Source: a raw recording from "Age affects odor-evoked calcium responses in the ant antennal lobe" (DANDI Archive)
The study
The authors image odour-evoked calcium signals in the antennal lobe of living clonal raider ants (Ooceraea biroi) about two weeks old (nurse-like) or two months old (forager-like), given general odorants, alarm pheromones or paraffin oil solvent, to ask whether odour coding differs with age.

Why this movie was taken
It is one of many recordings in that comparison, not chosen for what it shows. A 61-day-old clonal line B worker received 3% ethylpyrazine, a general odorant, triggered from 2.4 to 7.4 s. GCaMP6s (transgenes ObirOrco-QF2, 15xQUAS-GCaMP6s; also ie1-DsRed) reports calcium in Orco-positive olfactory sensory axons in the glomeruli. Right antennal lobe, stated as up lateral, right anterior, though the display may be rotated or mirrored. Two-photon; 40 volumes 1.21 s apart, 0 to 47.18 s; 0.385 µm per pixel. Top row: mean of 4 planes 25-70 µm deep; bottom row: 4 planes 85-130 µm deep. Left: fluorescence. Right: dF/F against the first 3 volumes (dark grey no change, brighter a rise, black a fall). Only 8 of 33 planes are used, so some glomeruli are missed. Planes are aligned in x and y only; depth shifts can cause flicker or mottling, and bleaching is uncorrected.

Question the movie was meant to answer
Does fluorescence in the antennal lobe change around the odour presentation, and if so where, when and in which direction?

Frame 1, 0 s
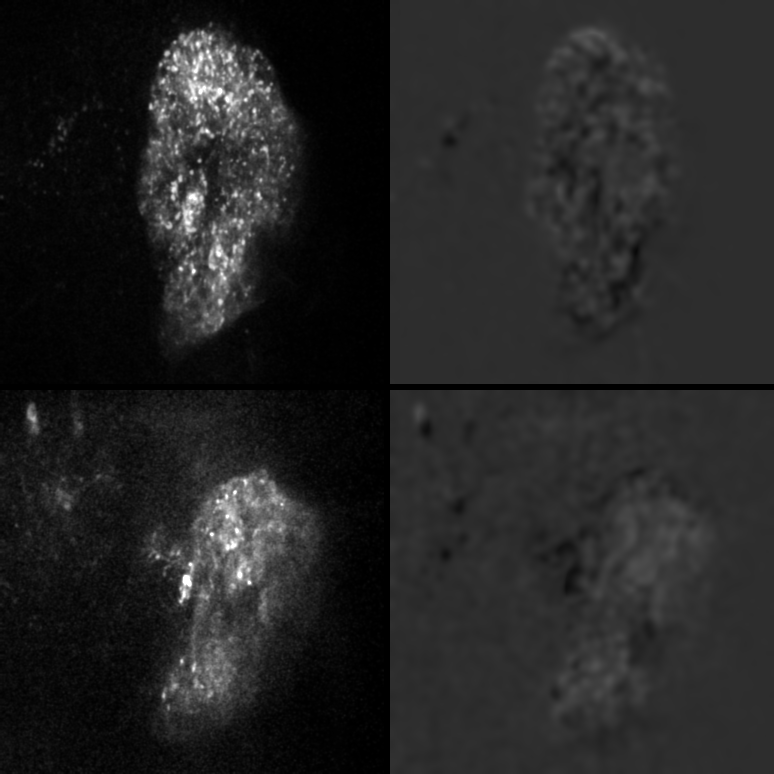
The antennal lobe is at rest here, before ethylpyrazine reaches the antenna. The tissue is the ant's first olfactory relay, where sensory neurons from the antenna end in glomeruli and synapse onto local and projection neurons. In insects generally, axons sharing a receptor type converge on one glomerulus, so an odour that opens Orco-containing receptor channels makes those axons fire, and calcium enters their terminals. GCaMP6s is in the Orco-positive axons only, so it will report this input and not the output of the projection neurons.

Resting indicator fluorescence already outlines the packed axon terminals. The shallow planes show a dense, punctate neuropil around a dimmer core, probably where glomeruli surround a region with few labelled terminals; the deep planes show a sparser lobe. Brightness at this stage mixes indicator amount with resting calcium, so bright puncta need not be active axons.

Against the baseline, which includes this volume, the shallow lobe has only fine mottling. The deep lobe is faintly raised over a broad area, without a glomerulus-sized focus, and more likely reflects a small depth shift or early bleaching than firing. The test is whether ethylpyrazine recruits a few glomeruli, many or none in these planes, and whether calcium rises or falls.

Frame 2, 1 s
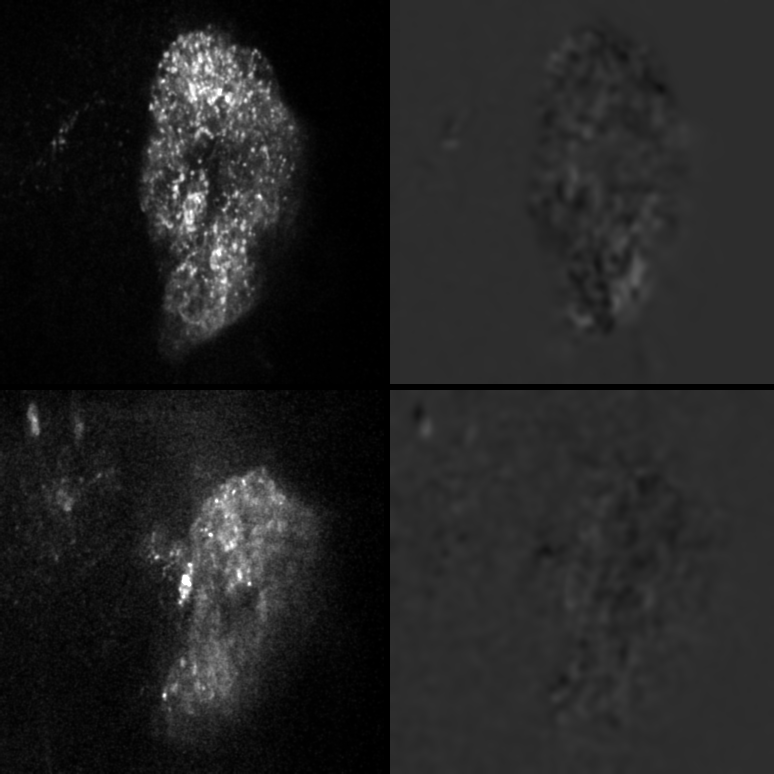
The antennal lobe is still at rest, since ethylpyrazine is not triggered until 2.4 s, so this interval shows how much the signal wanders without odour. At the narrow end of the shallow lobe, GCaMP6s fluorescence rises along one flank and falls in the tissue right beside it. The axon terminals there now outline a rounded, ring-like profile, probably the rim of a glomerulus. Neighbouring gains and losses together with a changed outline suggest the brain shifted slightly in depth, bringing different terminals into the planes; calcium entry into one glomerulus should instead brighten it with its shape unchanged. Spontaneous firing cannot be excluded, but nothing here requires it.

The faint, broad elevation in the deep lobe has gone, which fits a transient depth shift, although early bleaching could contribute. An odour response will therefore need to be larger than this flicker, glomerulus-shaped and sustained across volumes.

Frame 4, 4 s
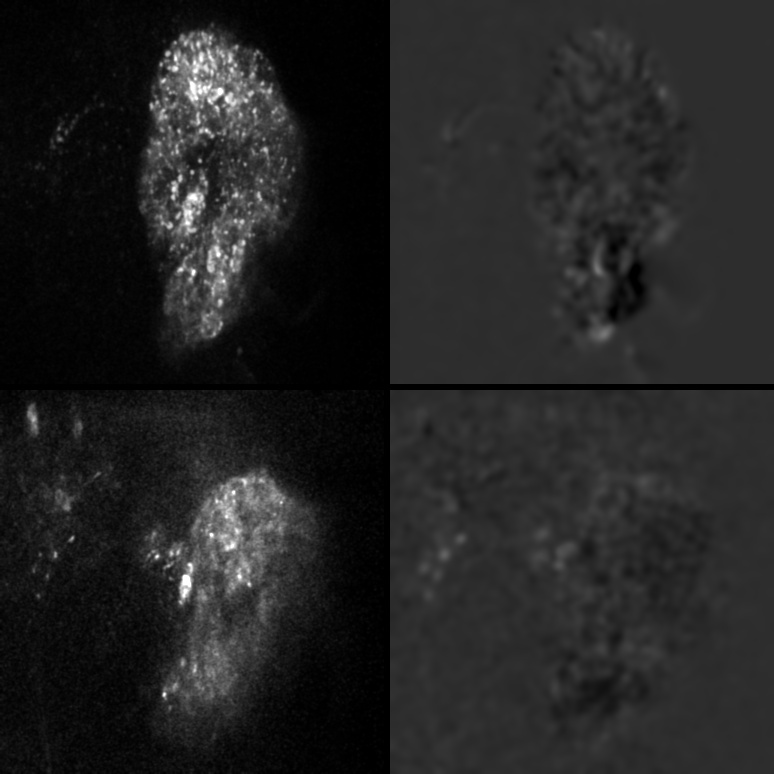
The antennal lobe moves just as odour delivery starts, and no clear calcium response to ethylpyrazine has emerged about 1.2 s after the trigger, when odour may only just be reaching the antenna. At the narrow end of the shallow lobe, one flank loses GCaMP6s signal and its outline draws inward, while the ring-like profile seen at 1 s gives way to differently arranged terminals. Lower calcium could dim axons but would not reshape the lobe, so the brain has probably shifted or tilted, perhaps from muscle or gut movement. The flank was already darkening by 2 s, at the trigger, too early for an odour effect.

A small rounded profile brightens at the tip of this end. It is glomerulus-like, so early calcium entry is possible, but it is newly outlined beside the shifting flank and needs to persist. Puncta beside the deep lobe also brightened by 2 s, which again favours movement; the deep neuropil itself shows no focal rise.

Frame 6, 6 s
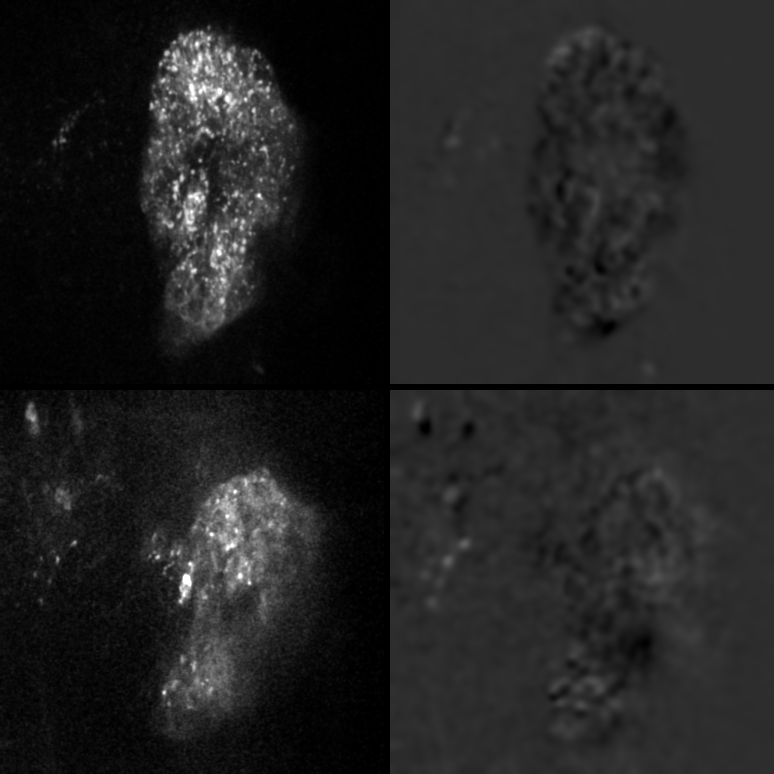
The antennal lobe settles back toward its earlier position while ethylpyrazine is still on, and no glomerulus shows a convincing calcium response about 3.6 s after the trigger. The narrow end of the shallow lobe keeps its dark flank and bright tip through 5 s. Within the next volume the flank refills, its outline fills out again, and the tip falls below baseline. Axons driven by a continuing odour would be expected to keep their calcium up, and GCaMP6s decays slowly, so the tip profile flagged at 4 s was most likely terminals moved into the planes, not early calcium entry.

The deep lobe brightens faintly around its broad end at 5 s, then becomes patchier as the flank at its waist darkens and its narrow end mottles. Structures beside the lobe show paired gains and losses, as displaced objects would, so movement probably explains much of this too. A weak response could be hidden, or responding glomeruli may lie in planes not shown.

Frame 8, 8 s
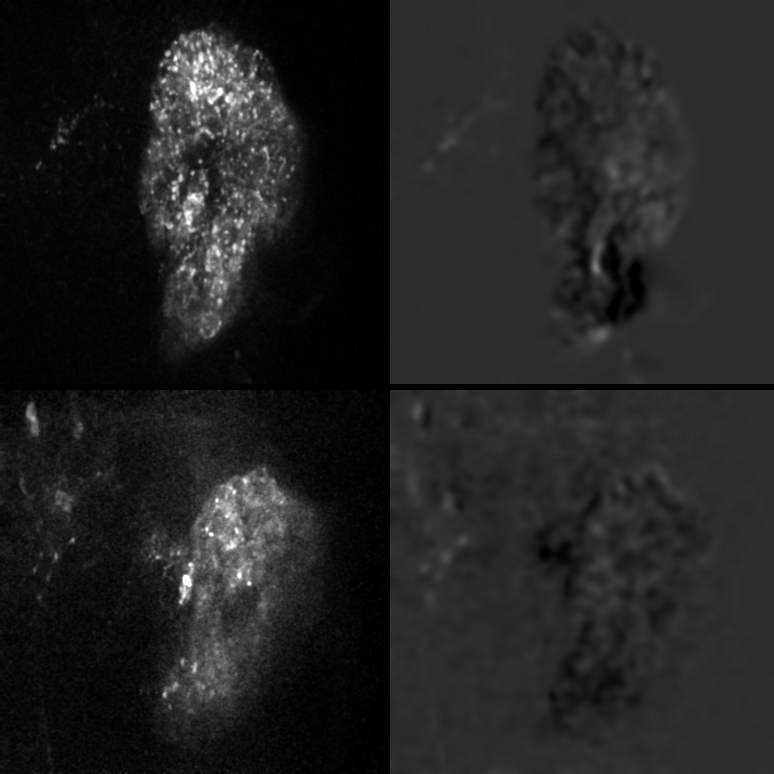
The antennal lobe swings back to the displaced position it held at 4 to 5 s as ethylpyrazine ends at 7.4 s, and the first candidate for an odour response appears in the shallow planes. At 7 s the shallow lobe's tip is still below baseline and its wide end mottles coarsely. By 8 s the flank of the narrow end has darkened and drawn inward again, while a small ring-like profile reappears at the tip. This return of the same dark flank and bright tip strengthens the case for recurrent movement, perhaps muscular, carrying different terminals into view. Presynaptic inhibition could lower axonal calcium, but would not redraw the outline.

A patch of the wide shallow lobe just beside its dim core is about 12% above baseline at 7 s and 19% at 8 s. The lobe was in nearly the same position at 4 to 5 s, when this patch was up by only 1 to 6%, so displacement alone explains it poorly. Calcium entering these axons is possible, though about 5 s after the trigger is late, and a fainter rise along the neighbouring flank blurs its border. It must persist through further movement to count. The deep narrow end dims slightly, probably from movement or bleaching.

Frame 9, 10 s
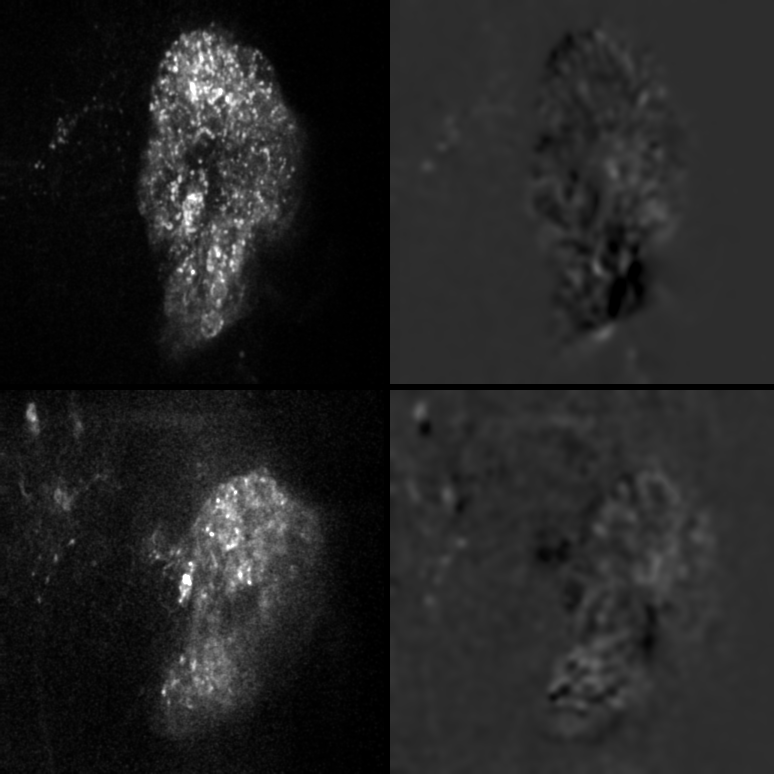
The antennal lobe keeps moving about 2.3 s after ethylpyrazine ends, and the deep neuropil now shifts most. Within one volume its narrow end goes from slightly dim to brighter, with GCaMP6s gains and losses finely interleaved, while the flank at the waist darkens. This resembles the pattern at 6 s, and small structures beside the lobe again show a gain next to a loss, as displaced objects would. Bleaching would not reverse like this, so movement is the likelier cause of the deep dimming at 8 s.

The broad deep end also rises faintly and diffusely. An after-odour calcium rise in the axons is possible there, but no single glomerulus stands out, and the rise coincides with the shift.

The shallow lobe stays displaced, with its dark flank and ring-like tip. Beside the dim core, the raised patch holds at about 18% for a second volume and is now more clearly focal, while the tissue around it stays near or below baseline. Because the lobe is again close to its position at 4 s, before this rise, the patch is becoming a better candidate for weak calcium entry into local axons. Its terminals brighten as separate puncta and do not yet fill one glomerulus evenly.

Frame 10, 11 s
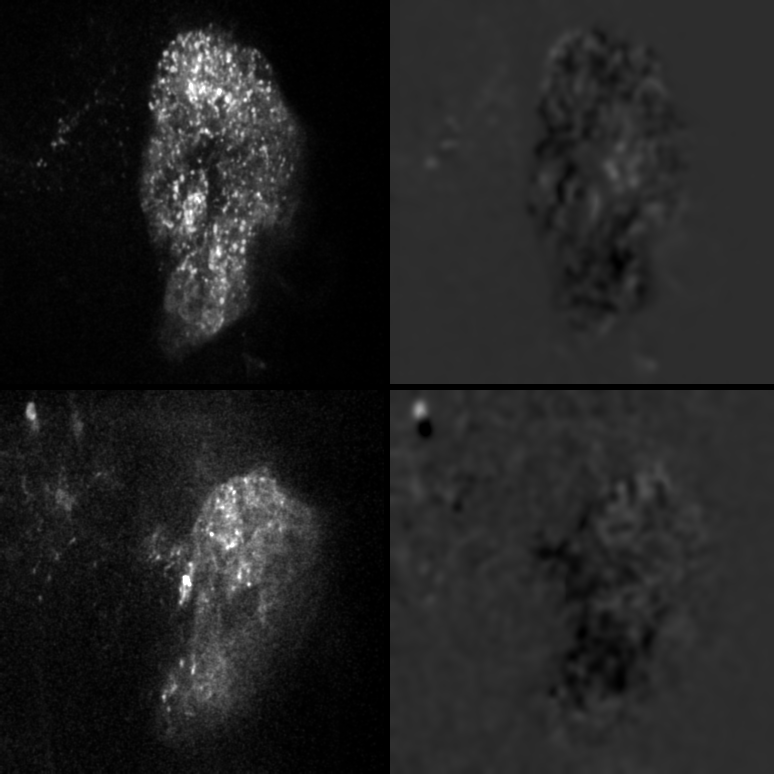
The antennal lobe shifts again about 3.5 s after ethylpyrazine ends, but the raised patch beside the shallow core stays in place. It is now about 23% above baseline, and roughly 19% above its level at 6 s, when the shallow lobe held a similar position. The dark flank of the narrow end has partly refilled and the bright tip has faded, so the narrow end changed strongly while the patch went on rising. Weak calcium entry into a small group of axons therefore becomes likelier than displaced terminals, although a depth shift too small to redraw the lobe remains possible.

The deep narrow end swings from mottled gain to broad loss within one volume. Its GCaMP6s texture becomes sparser and the darkening extends along the waist, while an isolated structure beside the lobe shows a stronger gain-loss pair, so tissue has moved relative to the lobe. Inhibition after odour could lower axonal calcium, but so abrupt a reversal with changed texture fits terminals leaving the planes better.

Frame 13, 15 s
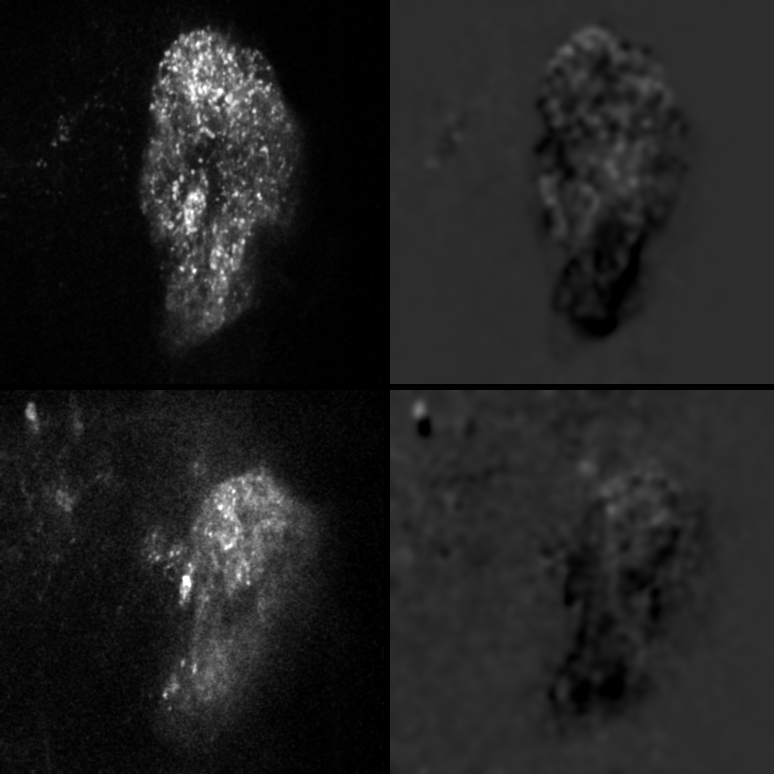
The candidate response beside the shallow core peaks near 12 s, about 5 s after ethylpyrazine ends, while the antennal lobe goes on moving around it. GCaMP6s fluorescence in this patch, about 13 µm across, reaches roughly 31% above baseline at 12 s and is still near 19 to 27% at 13 to 15 s. At 12 s the narrow end shows the familiar dark flank and bright tip, as at 4 s, when the patch was near baseline. The same few puncta stay raised through the later positions, which fits weak calcium entry into local axons, perhaps from lingering odour or an after-odour response. The patch remains punctate, so one filled glomerulus cannot be outlined.

The narrow end of the shallow lobe meanwhile moves out of its baseline position. By 13 s the tip has gone dark, and by 15 s a continuous dark rim runs down the flank and around the tip. The opposite, wide apex brightens along its edge in both depth ranges. Loss at one end with gain at the other fits displacement along the lobe's length, whereas inhibition should dim terminals without moving the outline.

The deep narrow end recovers slightly at 13 s, then darkens again in two patches, so its dimming is not simple bleaching.

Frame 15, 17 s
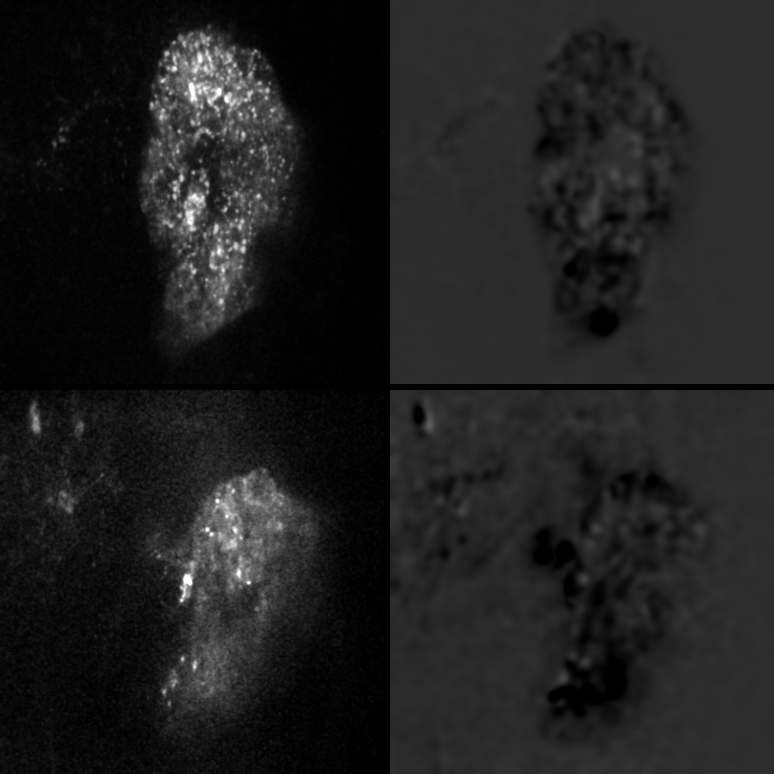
The antennal lobe abruptly leaves its displaced position about 9 to 10 s after ethylpyrazine ends. At 16 s it still shows the dark flank and bright wide apex; within the next volume the shallow flank refills and the apex gain disappears, while the deep apex turns dark. The isolated structure beside the deep lobe changes the direction of its gain-loss pair, and a cluster next to the waist nearly vanishes. Structures outside the lobe changing in the same volume point to shifted tissue, with depth likely involved since the cluster is lost without reappearing nearby.

The shallow tip keeps a compact, rounded loss. Its glomerulus-like size makes reduced axonal calcium possible, but this tip has appeared and disappeared with earlier movements, so terminals out of plane are likelier. The deep narrow end darkens strongly again, with the same ambiguity.

The patch beside the shallow core drops from about 24% to 7% above baseline in the same volume. One of its brightest puncta disappears while another keeps part of its gain, so terminals leaving the planes probably account for much of this fall. It cannot be read as calcium clearing, nor does it rule out the late odour response suggested by the preceding volumes.

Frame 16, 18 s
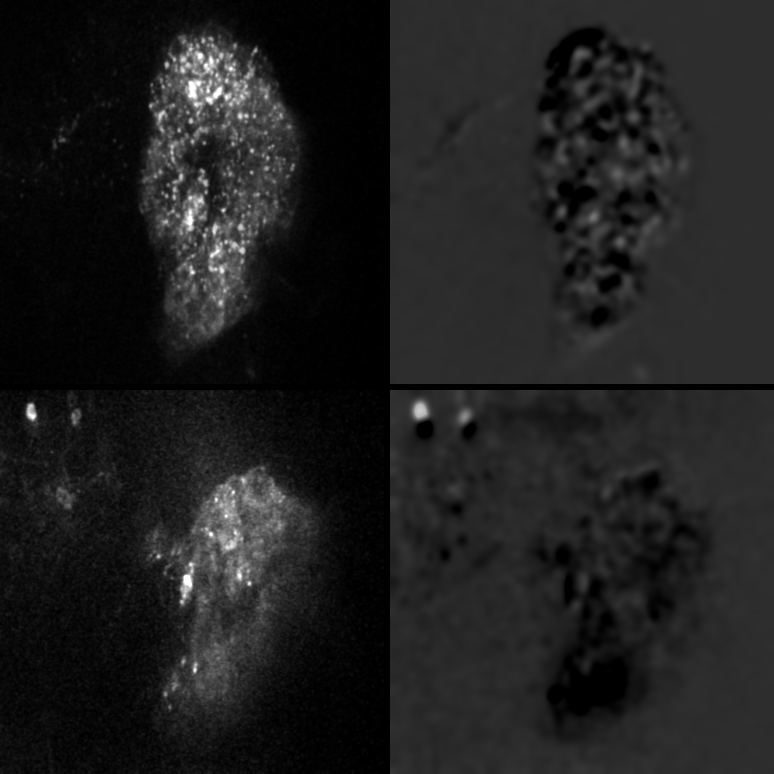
The antennal lobe shifts again about 11 s after ethylpyrazine ends, and this time terminals are displaced throughout the shallow neuropil. Fine gains and losses of GCaMP6s signal now interleave from the wide apex to the narrow end, while a dark rim forms along one side of the apex as its outline draws inward. A rounded profile, probably glomerular, emerges near the waist. Calcium entering particular receptor channels' axons should fill whole glomeruli, not produce this salt-and-pepper pattern.

Beside the deep lobe, two isolated structures show gain-loss pairs in the same direction, and the cluster that nearly vanished at 17 s partly returns, so tissue has moved relative to the lobe.

The raised patch beside the shallow core is broken up by this mottling. Its average is still about 13% above baseline, but neighbouring gains are just as strong, so this volume says nothing for or against a late response. Losses in the deep narrow end merge into one broader patch; lower axonal calcium or bleaching could contribute, but terminals leaving the planes remain likelier.

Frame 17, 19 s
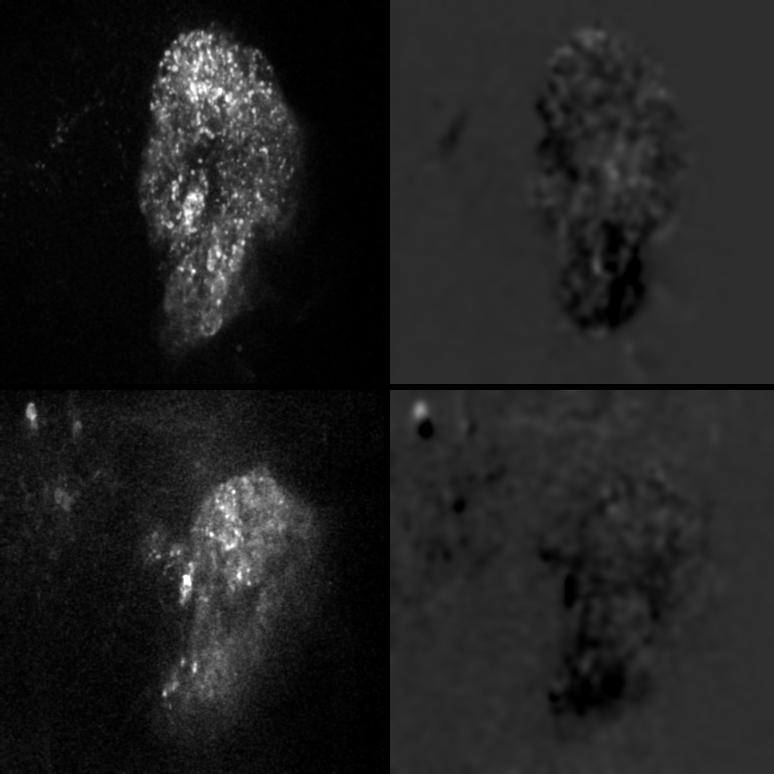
The antennal lobe springs back from its widespread displacement about 12 s after ethylpyrazine ends, but its narrow end settles into the recurrent displaced position. In the wide shallow part, the salt-and-pepper pattern and the apex's dark rim largely disappear within one volume, confirming that those terminals were shifted and not silenced. In the narrow end, the losses instead gather into a dark band along one flank as the outline draws inward, and a small ring-like profile reappears at the tip, much as at 4 and 8 s. The two ends thus move differently, probably because the lobe tilts or deforms.

The raised patch beside the shallow core is visible again in the same place, at about 17% above baseline. The lobe has returned to a position like that at 5 s, when the patch was near 6%, and at 12 s, when it reached 31%. This supports a small calcium rise that is now declining slowly, although further drift in depth could contribute to either change.

The deep narrow end partly recovers while the gain-loss pairs beside the lobe weaken, so part of its dimming was displacement, not bleaching.

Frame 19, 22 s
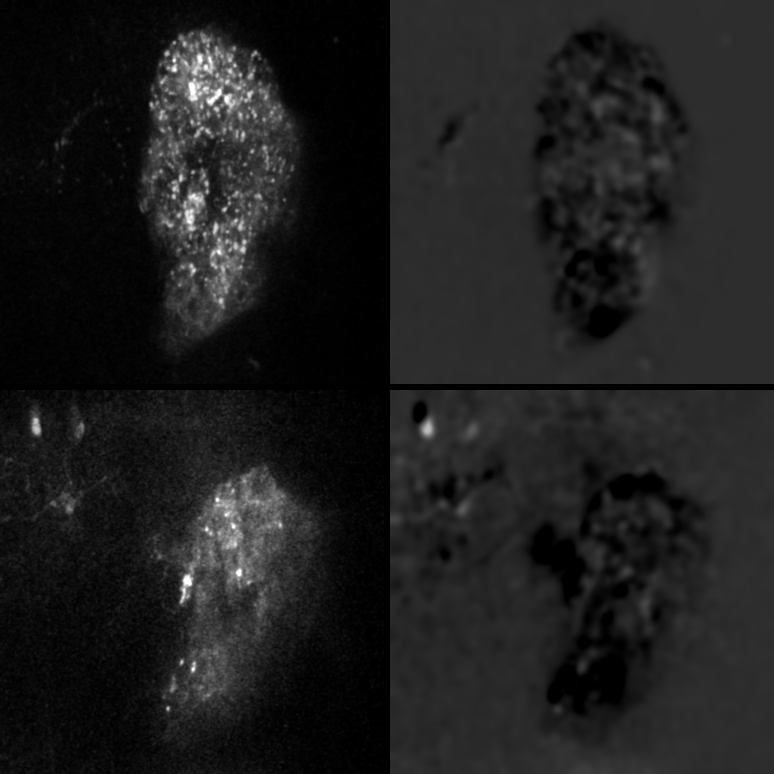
The antennal lobe makes its largest excursion so far in the deep planes about 14 s after ethylpyrazine ends, and depth is clearly involved. At 21 s the dark flank of the shallow narrow end refills, leaving a compact loss at the tip as at 17 s. By 22 s that loss has grown and the shallow terminals mottle, though less than at 18 s, while the deep apex and waist cluster fall steeply and the loss at the deep narrow end spreads. The isolated structures beside the deep lobe reverse their gain-loss pair, while fine branching processes, perhaps neurites or tracheae, stand out nearby. Widespread inhibition could lower axonal calcium across the deep lobe, but it would not bring out new structures outside it, so different tissue has entered the planes.

The similarity to 17 s suggests a recurring brain position, reached here more fully. The patch beside the shallow core is still about 16% above baseline at 21 s and falls to about 4% at 22 s. The excursion makes that last drop unreadable as calcium clearing, so the time course of the candidate response is lost here.

